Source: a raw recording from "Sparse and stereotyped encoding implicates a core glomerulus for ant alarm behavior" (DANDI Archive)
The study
The authors image odour-evoked calcium responses in the antennal lobe, the brain's first smell centre, of living clonal raider ants (Ooceraea biroi). They ask how alarm pheromones are represented across glomeruli and how alike this is between individuals. Ants were given alarm pheromones, general odorants or paraffin oil as control.

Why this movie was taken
It is one trial of many, not chosen for what it shows. A worker 92-99 days into adulthood (ObirOrco-QF2, 15xQUAS-GCaMP6s, ie1-DsRed) received 12% 4-methyl-3-heptanone, an alarm pheromone, from 2.3 to 7.3 s. GCaMP6s in olfactory sensory neuron axons brightens as calcium rises. Right antennal lobe; up is lateral, right anterior, though the picture may be rotated or mirrored. Left panel: fluorescence, dim planes brightened. Right panel: largest dF/F among planes against the first two volumes, black 0% or less to white +239%; falls are not shown. Each frame is a maximum projection of 8 of 33 planes (35-140 µm deep, 15 µm apart), so depth is lost. 40 volumes, about 1.2 s apart, 0-47.18 s; 0.385 µm per pixel. Sideways movement was corrected; depth drift or remaining movement can cause speckle, patches or bright edges at right.

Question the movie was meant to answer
Does fluorescence in the antennal lobe change around the odour stimulus, and if so where, when and for how long?

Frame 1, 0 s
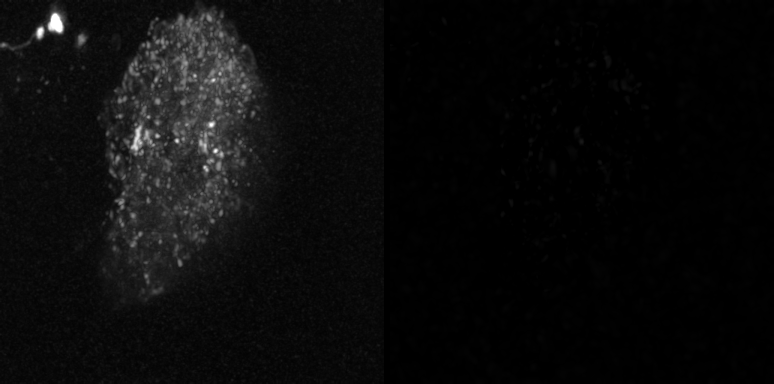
The antennal lobe is resting before the odour arrives, its sensory axon terminals carrying only baseline calcium. These axons come from olfactory sensory neurons in the antenna. In insects generally, neurons expressing the same odorant receptor converge on one glomerulus, a knot of synapses with projection neurons and local interneurons; clonal raider ants have about 500 glomeruli. Receptors work with the co-receptor Orco, so the Orco driver places GCaMP6s in most of these neurons while the lobe's own neurons should remain unlabelled. When an odorant opens the receptor channels, spikes travel to the terminals, calcium enters through voltage-gated channels and transmitter is released; GCaMP6s reports that presynaptic calcium.

The trial asks which glomeruli receive input when 4-methyl-3-heptanone reaches the antenna at 2.3 s: a few, or a broad set.

Now the axon terminals fill an elongated lobe with dense, punctate resting fluorescence, brighter where the reporter is more abundant or resting calcium is higher. Very bright bodies with a thin process lie outside the lobe, probably labelled cells or neurites of unknown identity. The dF/F map is nearly empty, as expected, because this volume helps define the baseline; its faint specks are consistent with noise or slight movement.

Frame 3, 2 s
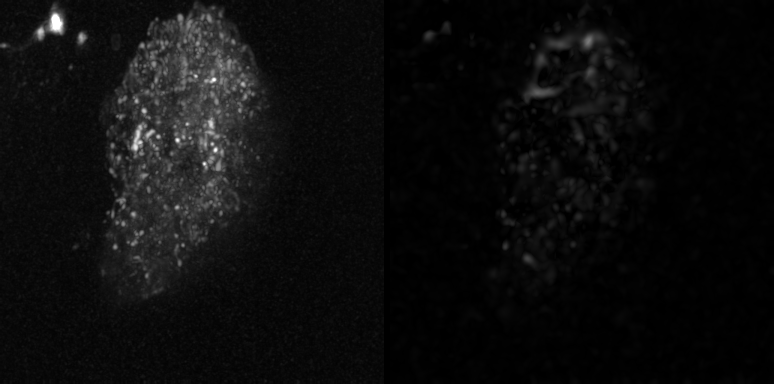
The brain probably shifts slightly just as the odour is due, and a calcium response cannot yet be separated from that shift. The axon terminals stayed at baseline through the second volume. In this one, weak dF/F speckle appears across the whole lobe, along with stronger curved bands and rims near its lateral end. The bright bodies outside the lobe also change shape and relative brightness, and many terminal puncta are rearranged, which points to tissue moving through the imaging planes, perhaps by muscle or haemolymph pulsation or a startle to the airflow.

This volume falls close to the 2.3 s valve opening, so some receptor neurons could already be firing. Calcium entering the terminals of one receptor type should fill a compact glomerulus, whereas these rims partly surround dark centres. If 4-methyl-3-heptanone is driving input, such patches should strengthen and persist while it is delivered.

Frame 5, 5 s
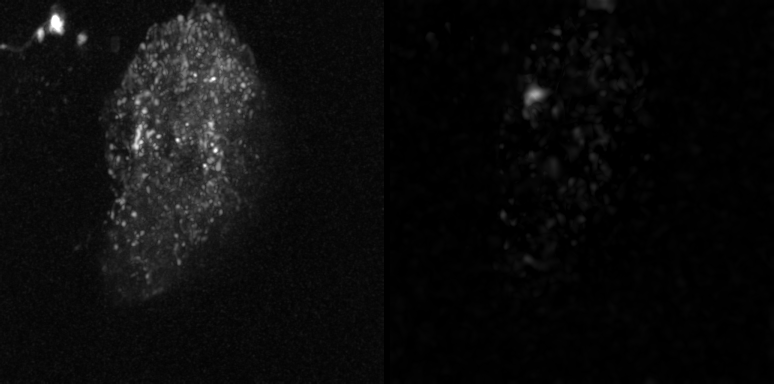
One small cluster of sensory axon terminals is probably responding to 4-methyl-3-heptanone. At 4 s, most of the rims near the lateral end have faded, supporting the earlier reading of a brief tissue shift. One spot near the lobe's edge, where a curved band lay, persists and by 5 s has become a compact patch, clearly stronger than anything else on the dF/F map and averaging about 80% above baseline. Solid filling is what calcium entering the converged terminals of one receptor type should produce, so this is probably a single glomerulus, or a few overlapping in depth.

The rise over more than one volume after valve opening fits odour delivery plus GCaMP6s's slow kinetics. The same terminals also brighten by about half in the fluorescence itself, so the patch is not just a small change divided by a dim baseline. Elsewhere, only weak shifting speckle remains, giving no sign yet of broad recruitment. Because the patch overlaps the earlier band, residual movement may contribute; growth while the band keeps fading would argue against that.

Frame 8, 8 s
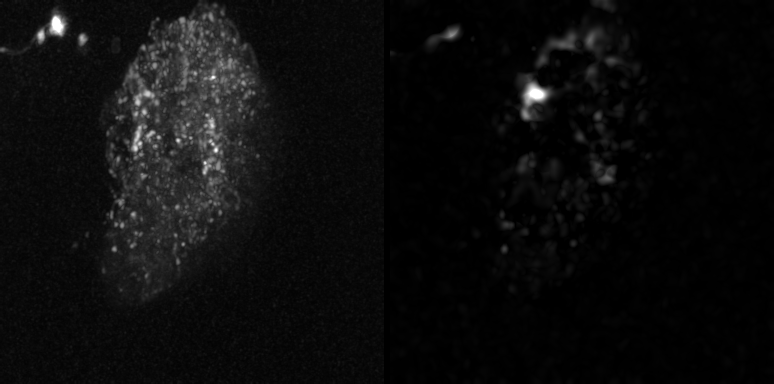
Two groups of sensory terminals gain calcium while 4-methyl-3-heptanone is delivered: the bright patch and a weaker cluster across the lobe. The patch averages about 80% above baseline at 5 s, 140% at 7 s and 185% at 8 s, and its fluorescence roughly doubles. Up to 7 s the curved band near the lateral end stays faint, so this growth is much more likely odour-driven firing than leftover movement. The peak about a second after valve closure may reflect odour lingering at the antenna or slow GCaMP6s.

The cluster climbs smoothly from about 8% at 5 s to 38% at 8 s, keeping one place and outline without following the band. A second, weaker receptor input is therefore probable; in another trial of this ant with the same odour, terminals at the matching place brightened too. Terminals on the patch's medial flank and a small adjoining spot also rise, perhaps neighbouring glomeruli. Two or a few inputs fit other clonal raider ants, in which this odour drove only a handful of about 500 glomeruli (PMC11265976).

At 8 s the band returns and the body outside the lobe moves, so a tissue shift may inflate the patch's last step.

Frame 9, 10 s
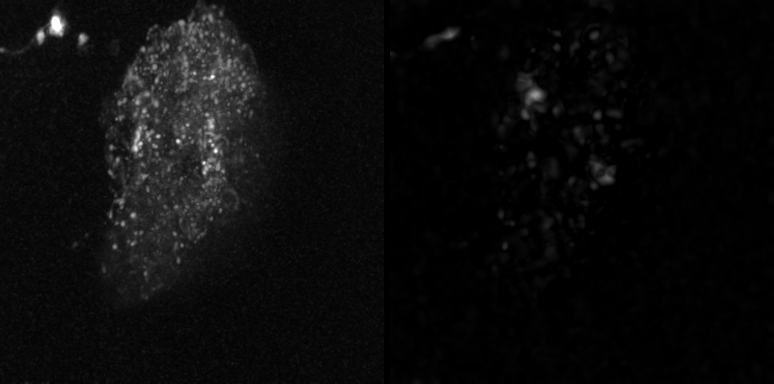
The patch loses about two-thirds of its signal in one volume, from 185% above baseline at 8 s to 66% at 10 s, but calcium clearance alone is a doubtful explanation. Receptor firing may have dropped nearly 3 s after valve closure, letting pumps and exchangers lower calcium. However, the curved band vanishes in the same step and the whole lobe dims by about 4%, so the imaging planes probably now cut the tissue at a different depth. The body outside the lobe remains displaced, so the brain has not simply returned to its starting position.

The weaker cluster across the lobe keeps almost all its signal, falling only from 38 to 34%. Its terminals therefore probably still hold calcium from odour-driven firing, sustained by residual odour, continued spiking or slow GCaMP6s unbinding. Its steadiness through the shift also makes movement a poor explanation for its earlier rise. The small spot beside the patch loses about half its signal, so the planes probably shifted for the whole patch region.

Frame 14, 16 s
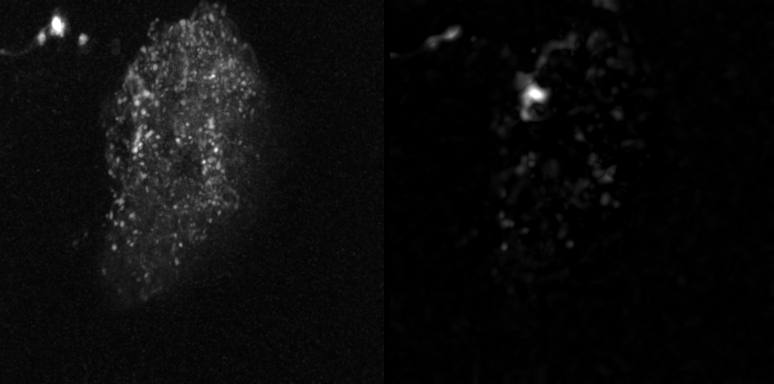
The weaker cluster across the lobe is now losing calcium steadily while the bright patch swings with the tissue. The cluster holds about 34% above baseline to 12 s and then declines smoothly, to 27% at 13 s and 21% at 16 s, more than 8 s after valve closure. Fading odour and falling receptor firing, with slow clearance of terminal calcium, would produce this; a small depth drift may also hasten the fall. Rise during delivery followed by gradual decay is the clearest odour-like time course in the lobe.

The patch stays low at 11 s, climbs over the next two volumes and fluctuates near the top of the dF/F scale from 13 to 16 s. Renewed firing to lingering 4-methyl-3-heptanone could raise calcium again, but the curved band toward the lateral end returns with the rebound. The cluster shows no matching rebound, so lobe-wide renewal of odour input is unlikely and movement probably drives most of the patch's recovery. Prolonged calcium in the patch remains plausible, with its size uncertain. Labelled material outside the lobe stays displaced, though it does not follow the band closely.

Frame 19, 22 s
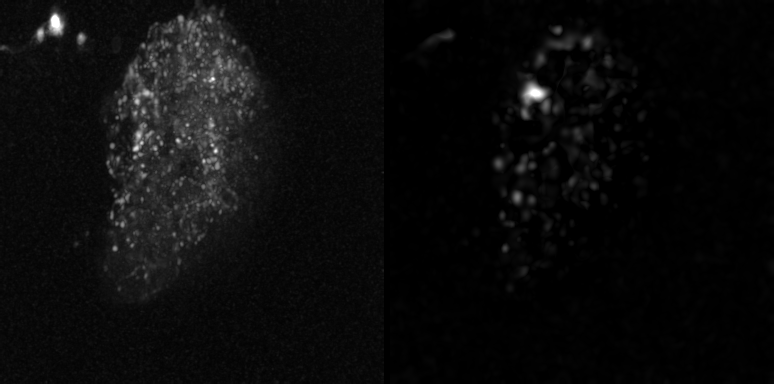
The cluster across the lobe returns most of the way to baseline, whereas the bright patch stays high and its size follows tissue position. The cluster falls from 21% above baseline at 16 s to about 9% at 18 s and stays low, suggesting that its receptor input has largely ended about 11 s after valve closure. Terminals on the patch's medial flank also fade, from about 35-45% near 13 s to 14% at 22 s. These declines make sustained odour drive to every responding input unlikely.

At 17 s the patch halves as the curved band near the lateral end nearly vanishes and the body outside the lobe loses signal; patch and band are back by 18 s. A pause in firing could lower terminal calcium that fast, but the band moving in step makes a brief tissue slip the better explanation. Even at 17 s, with little band, the patch is the strongest signal in the lobe, at about 87%. Its terminals may keep calcium longer than their neighbours, or they may be sampled at a changed depth.

From 19 s, small round spots strengthen along the same edge, farther from the lateral end. Slow depth drift explains this scatter better than late recruitment of glomeruli.

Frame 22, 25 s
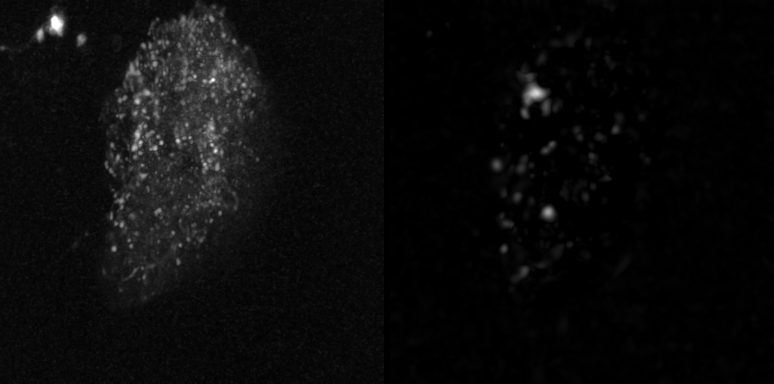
The bright patch no longer behaves like the odour-driven terminals beside it. By 25 s its medial flank, which rose during delivery, has faded to about 5% above baseline, and the cluster across the lobe is equally low, as expected once receptor firing ends and calcium is cleared. The patch core stays near the top of the dF/F scale to 24 s and is still about 115% at 25 s, higher than at 17 s when the band near the lateral end was also faint. Lasting calcium in one receptor type's terminals is possible, but a depth offset that has grown since baseline explains the rise at least as well. The core's dimming at 25 s comes as the band fades. A faint lateral extension remains beside it.

A separate round spot appears abruptly at 24 s in the medial half of the lobe and persists at 25 s. Its solid shape would fit one glomerulus receiving a late or spontaneous burst of receptor firing. However, it appears about 17 s after valve closure, while curved streaks emerge near the lobe's medial end, so a bright terminal drifting into a sampled plane is equally plausible. Elsewhere speckle thins, giving no support for late widespread recruitment.

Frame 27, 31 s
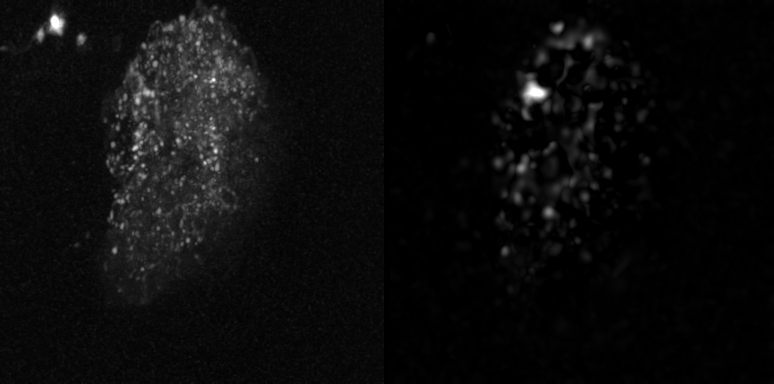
The patch core may still hold raised calcium 24 s after valve closure, but the steps in its signal follow tissue movement. It brightens at 27 s with the band near the lateral end, dims at 28-29 s as the band disappears, then returns to the top of the dF/F scale at 30-31 s with the band. Renewed receptor firing is therefore a poor explanation for the final rise.

In the band-poor volumes at 25, 28 and 29 s the core stays at about 110-125% above baseline, showing no decay. The small adjoining spot, in contrast, slips from 33 to 23% over the same volumes, and the medial flank and the cluster across the lobe remain near baseline. Lingering odour would have to sustain one receptor type alone, so a lasting depth offset in the core is now at least as likely.

The medial spot persists but fades slowly without following the lateral band, leaving calcium clearance and drift both possible. By 31 s, speckle and thin branching streaks spread through the lobe; their shapes suggest displaced boundaries between glomeruli rather than newly recruited axons.

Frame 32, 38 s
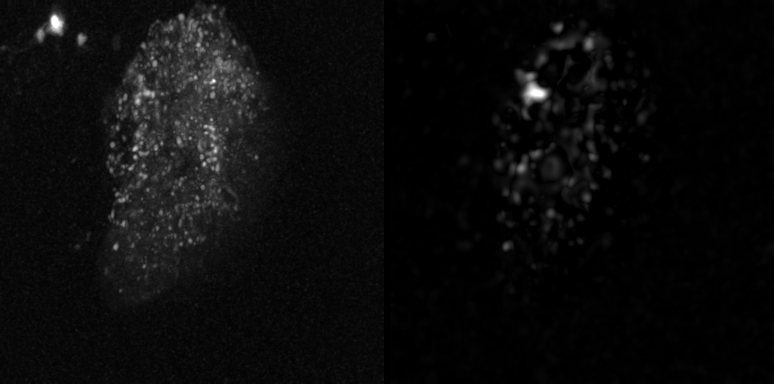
The patch core shows no sustained recovery toward baseline about 31 s after valve closure, but movement still dominates its volume-to-volume changes. It weakens at 33 s, when the band near the lateral end is almost gone, then rebuilds and returns to the top of the dF/F scale at 36-38 s with the band. Even at 33 s it is about 113% above baseline, while its medial flank and the cluster across the lobe stay near baseline. The core's terminals could retain calcium from lingering odour or prolonged firing, but a lasting depth offset fits as well or better.

The extension on the patch's lateral side flickers: it strengthens at 34 s, when the band is still weak, more than halves at 35 s, then more than triples at 36 s. Such jumps in opposite directions fit a neighbouring glomerulus slipping in and out of the sampled planes better than fresh receptor recruitment this late.

A faint rounded area in mid-lobe is clearest at 33-35 s, weaker at 36 s and clearer again at 38 s; changed sampling or weak late input could both produce it. The medial spot keeps fading, so it gives no evidence of sustained late input.

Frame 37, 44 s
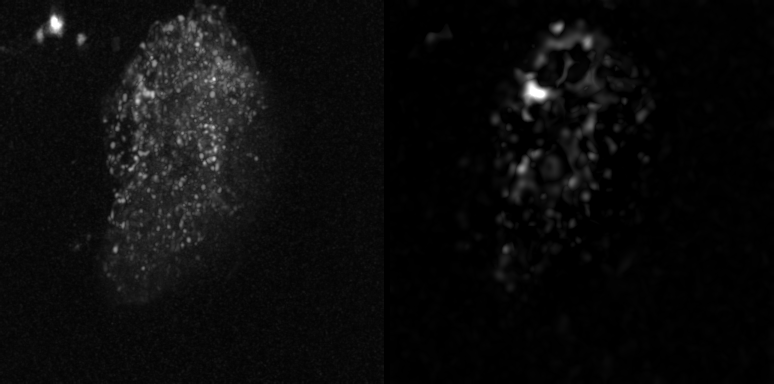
The patch core still shows no return toward baseline about 36 s after valve closure, far longer than GCaMP6s unbinding alone could explain. It dims at 41 s as the band near the lateral end weakens sharply, then returns to the top of the dF/F scale at 42-44 s with the band, so this rebound is better explained by movement than by renewed firing. At 41 s the core is about 157% above baseline, compared with roughly 115% in the similarly faint-band volumes at 25 and 33 s. A signal that grows this late does not resemble calcium being cleared after a 5 s odour; accumulating depth offset is the simpler explanation, though lasting depolarisation of these axons is not excluded.

The mid-lobe area stays visible throughout, including alongside the band at 40 and 42-44 s. Its ring-like form may be a glomerulus's rim sampled at a new depth; a weak late input is less likely. The patch's lateral extension neither grows nor clearly fades, giving no support for spreading recruitment, and the cluster across the lobe remains near baseline.

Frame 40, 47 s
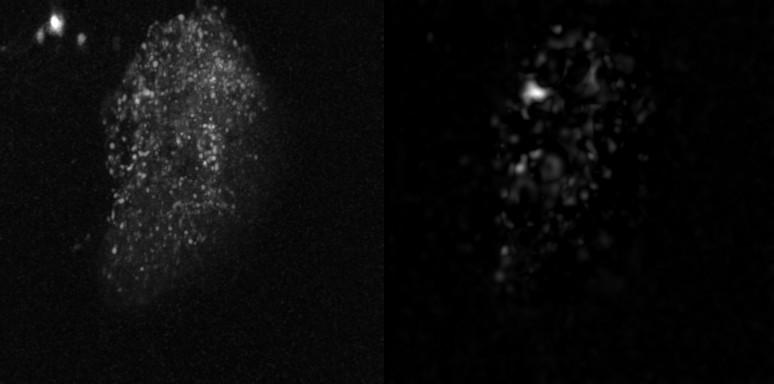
The patch core ends the recording well above baseline, about 40 s after valve closure, and its final dimming does not clearly show recovery. It weakens after 45 s as the band near the lateral end and the patch's lateral extension fade too. Tissue slipping partly back explains this joint decline better than calcium clearance confined to one receptor type's axons. With the band similarly weak, the core was about 160% above baseline at 13 and 35 s and is 150% now, so little or no decay is evident.

The mid-lobe area becomes slightly clearer while the band fades, so it does not share that movement. Its ring-like form still fits a glomerulus resting at a shifted depth at least as well as weak late input.

Overall, the best-supported response to 4-methyl-3-heptanone is sparse: terminals in and beside the patch, plus the weaker cluster across the lobe, gained presynaptic calcium during delivery. The cluster and the patch's medial flank returned most of the way to baseline within about 11 to 18 s of valve closure. How long the core's input lasted remains unresolved, because lingering odour or prolonged firing cannot be separated from a lasting depth offset here.

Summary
Olfactory sensory neurons turn odorant binding into spikes, and calcium entering their terminals in the antennal lobe releases transmitter; GCaMP6s reports that calcium. At 0 s the terminals were at baseline. At 2 s, near valve opening, the tissue probably shifted, producing rims and speckle. By 5 s one compact patch near the lobe's edge, toward its lateral end, stood out, and it reached about 185% above baseline at 8 s. From 6 s a weaker cluster across the lobe rose smoothly to 38% at 8 s. Each probably marks the converged axons of one receptor type, or a few adjoining types. The cluster held to 12 s and fell to about 9% by 18 s without following tissue movement; the patch's medial flank also returned near baseline by 25 s. The patch core instead dropped at 10-11 s, rebounded by 13 s and then rose and fell with a curved band near the lateral end that marks movement. It was still about 150% at 47 s. Later spots, streaks and a mid-lobe ring came more probably from drift than from recruited input.

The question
Mostly answered for where and when, partly for how long. Fluorescence changes around the stimulus in at least two places: the patch near the lateral edge, clear by 5 s, and the weaker cluster across the lobe, rising from 6 s. Both are strong at 8 s, just after delivery ends. The cluster falls to half its peak by about 16 s and is near baseline from 18 s. This is probably a sparse response in a few glomeruli. The same two places brightened in another trial of this ant with 4-methyl-3-heptanone, and the cluster also responded to 4-methyl-3-hexanol, so it is not specific to one odour. Exact onset is uncertain because movement coincides with valve opening. The core's duration is unresolved: its signal persists to 47 s, but so may a depth offset. Weak or falling responses elsewhere could be missed, and without this ant's paraffin oil control, airflow or movement effects cannot be fully excluded.

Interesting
1. The patch core lasts about 40 s after valve closure, while neighbouring terminals fade. With the band faint, it rises from about 87% at 17 s to 157% at 41 s, which suits growing depth offset better than calcium being cleared. Receptor neurons may instead keep firing. Confidence in prolonged calcium is low. Test with paraffin oil trials, odour measurement at the antenna, and separate planes corrected against a calcium-insensitive marker in the same axons.

2. The cluster across the lobe and the patch's medial flank outlast delivery by several seconds before fading. Odour may clear slowly from the antenna, or receptor firing may adapt and stop slowly. Confidence is moderate that this is calcium, because it recurs in another trial, and low for its cause. Test by recording from the antenna with brief pulses and a concentration series.

3. Tissue shifts appear near valve opening and recur. The bright bodies outside the lobe move as well, but mostly not in step with the band, so different parts of the head tissue may move separately. The ant may be reacting to odour or airflow, or muscles may pulse spontaneously. Confidence is moderate for movement, low for its cause. Test by filming antennae and body during odour, air-only and no-stimulus trials.

